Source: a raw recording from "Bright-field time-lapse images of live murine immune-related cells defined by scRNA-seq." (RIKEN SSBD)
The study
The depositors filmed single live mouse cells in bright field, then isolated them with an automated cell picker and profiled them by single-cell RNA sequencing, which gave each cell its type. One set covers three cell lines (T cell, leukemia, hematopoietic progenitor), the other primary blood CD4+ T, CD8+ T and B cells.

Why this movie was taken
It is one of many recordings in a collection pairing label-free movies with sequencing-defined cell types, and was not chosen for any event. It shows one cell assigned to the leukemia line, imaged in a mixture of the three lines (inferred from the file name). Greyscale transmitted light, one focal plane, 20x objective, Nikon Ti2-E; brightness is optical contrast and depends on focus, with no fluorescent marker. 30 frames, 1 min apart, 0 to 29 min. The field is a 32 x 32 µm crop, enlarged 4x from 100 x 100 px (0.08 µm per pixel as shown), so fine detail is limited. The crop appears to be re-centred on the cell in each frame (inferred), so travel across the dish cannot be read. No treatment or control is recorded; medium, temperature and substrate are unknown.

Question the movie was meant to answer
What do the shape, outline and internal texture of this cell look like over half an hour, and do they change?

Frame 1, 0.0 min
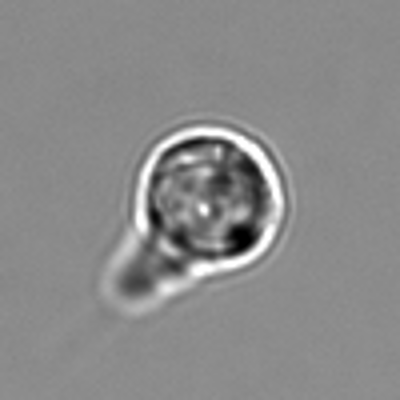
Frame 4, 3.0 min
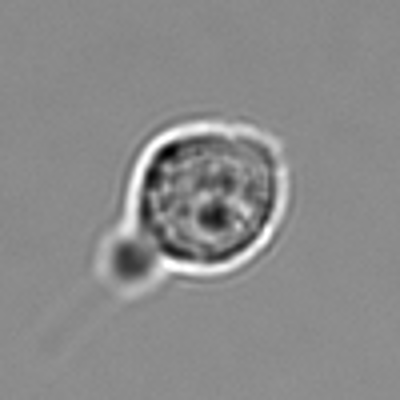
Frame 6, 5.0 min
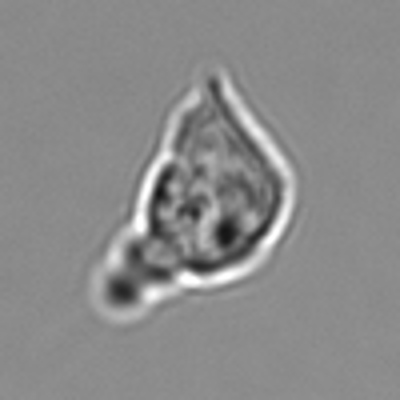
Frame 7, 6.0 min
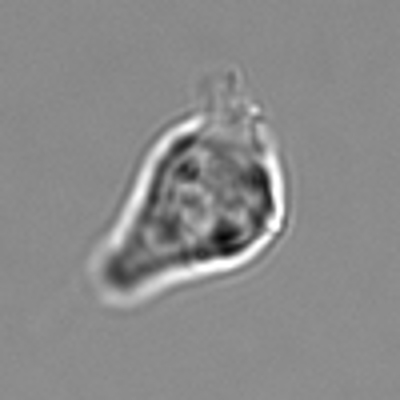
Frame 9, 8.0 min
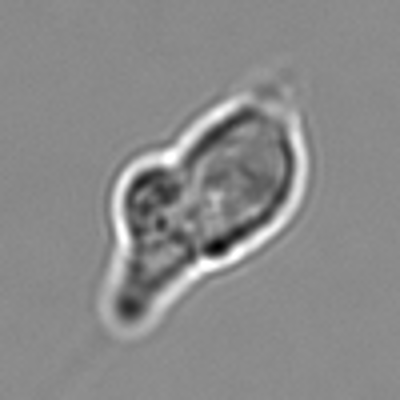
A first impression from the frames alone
The cell keeps one hand-mirror tail for 30 minutes while every front fails. Seen: the same tail is present in all 30 frames, while no front lobe, sheet or spike keeps its form for more than about two minutes. Known: 'hand-mirror' cells with a uropod-like handle are described in leukaemias and activated lymphocytes. Inference: rear identity in this cell is far more stable than front identity, so the tail may hold the polarity and bias where fronts restart. A tail held passively by a stuck tether would look similar.

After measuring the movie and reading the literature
A leukemia cell keeps its tail
For half an hour this mouse leukemia cell kept one knob-like tail while its front changed shape almost every minute, and so clearly did one of three other leukemia cells viewed; this looks like the ordinary rear of a polarised white blood cell, and whether the tail steers the front was not tested.

A crawling leukocyte has a busy front and a quieter rear, the uropod. The question was whether this leukemia cell shows something beyond that.

What cannot be decided comes first. Whether the tail stores polarity or steers new fronts needs markers, perturbation or matched transcripts, and none was available. The nearest proxy, how closely the front opposes the tail frame by frame, is barely better than shuffled in this cell (p = 0.04), absent in a second (p = 0.26), and strong in a third mainly because of one turn whose order is ambiguous.

What is seen is simple. A knob sits on one side in all 30 frames, about 5 um beyond the body, drifting 41 degrees and growing slightly. Opposite it, sheets, spikes and lobes replace one another. Front direction changes 26 degrees per minute at the median, the tail's 5.6. Twelve of 17 front runs last a single frame, but one sector holds for six frames, so the front is less random than the title suggests, and 1-min sampling may exaggerate turnover.

'Every front fails' is not supported. A faint fixed background lets crops be registered; cross-movie matches never pass and a T cell stays put. On this measure the cell ended about 36 um away, opposite the tail, with the tip carried along. Yet its larger steps are only weakly forward (cos 0.22, p = 0.11), five of sixteen going backward. A round progenitor cell was displaced 146 um, so flow or stage error may contribute. A rigid fixed anchor is disfavoured; a stretching or slipping tether is not.

Counting this cell, a clear lasting knob occurs in 2 of 4 leukemia cells. In the other it survives a turn, though its tail swings more. A third has a consistent rear and streak with a weak tail; the fourth has changing lobes and separate-looking spots on one side late in the movie, but no single tail. One T and one progenitor cell are round. This says nothing about the frequency in the line.

The idea is established. In human T-leukemia cells a stable uropod accompanies a stable migration axis (PMC2808253); the strong rear of neutrophil-like HL-60 cells resists redirection through myosin II, with no significant effect of ERM inhibition (PMC8595366); amoeboid cells combine longer rear and shorter front memory (PMC7877599); CLL cells polarise spontaneously (PMC7010256). The record does not mention tails, and no paper was located. Verdict: a real, ordinary observation; the steering claim is untested.

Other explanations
1) Passive tail held by an elastic tether: about 17% as main cause; a contribution is more likely. FOR: streak behind the tail by eye; backward displacement with the tail still in place; tip a little steadier than body in frames 1-8 (SD 0.62/0.62 vs 0.95/1.09 um), though in frames 23-27 the difference is small (1.09/0.61 vs 1.25/0.69). AGAINST: the tip travels about 40 um, so an anchor must stretch or slip; plate3_76 has a bulbous lasting tail without an obvious streak in the views, but no streak-enhancing filter was run on it.
2) Attached debris, second cell or stalled bleb: about 7%. FOR: plate3_76's knob looks almost separate in several frames. AGAINST: in the main cell the knob looks continuous with the body and its neck widens and narrows (frames 7, 9, 20, 30).
3) Image artefact for the tail itself: about 1%. No repeated frames (mean differences 7.8-13.3 grey levels); frames were not averaged or projected; re-centring shifts but does not rotate the crop. One focal plane could hide or blur fronts out of focus, and 1-min sampling could exaggerate front turnover.
4) Apparent travel is stage error or flow: about 25% for the large jumps. The T cell is stable, but the round progenitor cell is displaced 146 um and then stops, so displacement alone does not prove crawling.

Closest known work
NEAREST: PMC2808253 (opened, passages read): human CCRF-CEM T-leukemia cells; a stable uropod 'could dictate the axis of migration'; without microtubules uropod-like protrusions are transient and cells turn often. Same: lasting uropod and axis. Differs: human line, CXCL12 and ICAM-1, markers and drugs.
PMC8595366 (opened, passages): HL-60 neutrophil-like cells; a strong rear is refractory to new input through RhoA/ROCK/myosin II; ERM inhibition had no significant effect. Differs: optogenetics in channels, causal.
PMC7877599 (opened, passages): Dictyostelium, with similar memories reported in neutrophils; short memory of pseudopod position, longer rear-myosin memory of the axis.
PMC7010256 (opened, passages): 10-38% of cultured CLL cells polarise spontaneously, with CD50 at the uropod.
PMC9763939 (opened, passages): MEC-1 CLL cells with pronounced uropods under confinement.
PMC1524978 (not opened; abstract): hand-mirror T cells in an effusion.
LEFT AS NEW: only another example, label-free, in an unnamed mouse leukemia line, with 1-min tail and front angles from one cell.

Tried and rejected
Mask-opening tail area mixed front spikes with tail; replaced by polar outlines. Tail-follows-front regression (main r = -0.12, p = 0.73; plate3_76 r = 0.31, p = 0.05; plate16_79 r = 0.41, p = 0.01) not used: tail-angle noise alone gives positive values. Front-returns-to-axis regression (r = -0.57 to -0.68) not used for the same reason. Lead-lag in plate3_76: one event, conflicting with raw angles. Signed move-tail alignment: main 0.22 (p = 0.11), plate3_76 0.56 (p < 0.001), plate16_79 -0.12 (p = 0.75); circular-shift nulls average 0.24, 0.35 and -0.06, so frame-by-frame coupling is not shown in any cell. The axial test came after these, so its p values are post hoc. An earlier count of one-frame front runs (13) was wrong; the output gives 12 of 17. Streak angle, marker and transcript tests were not done.

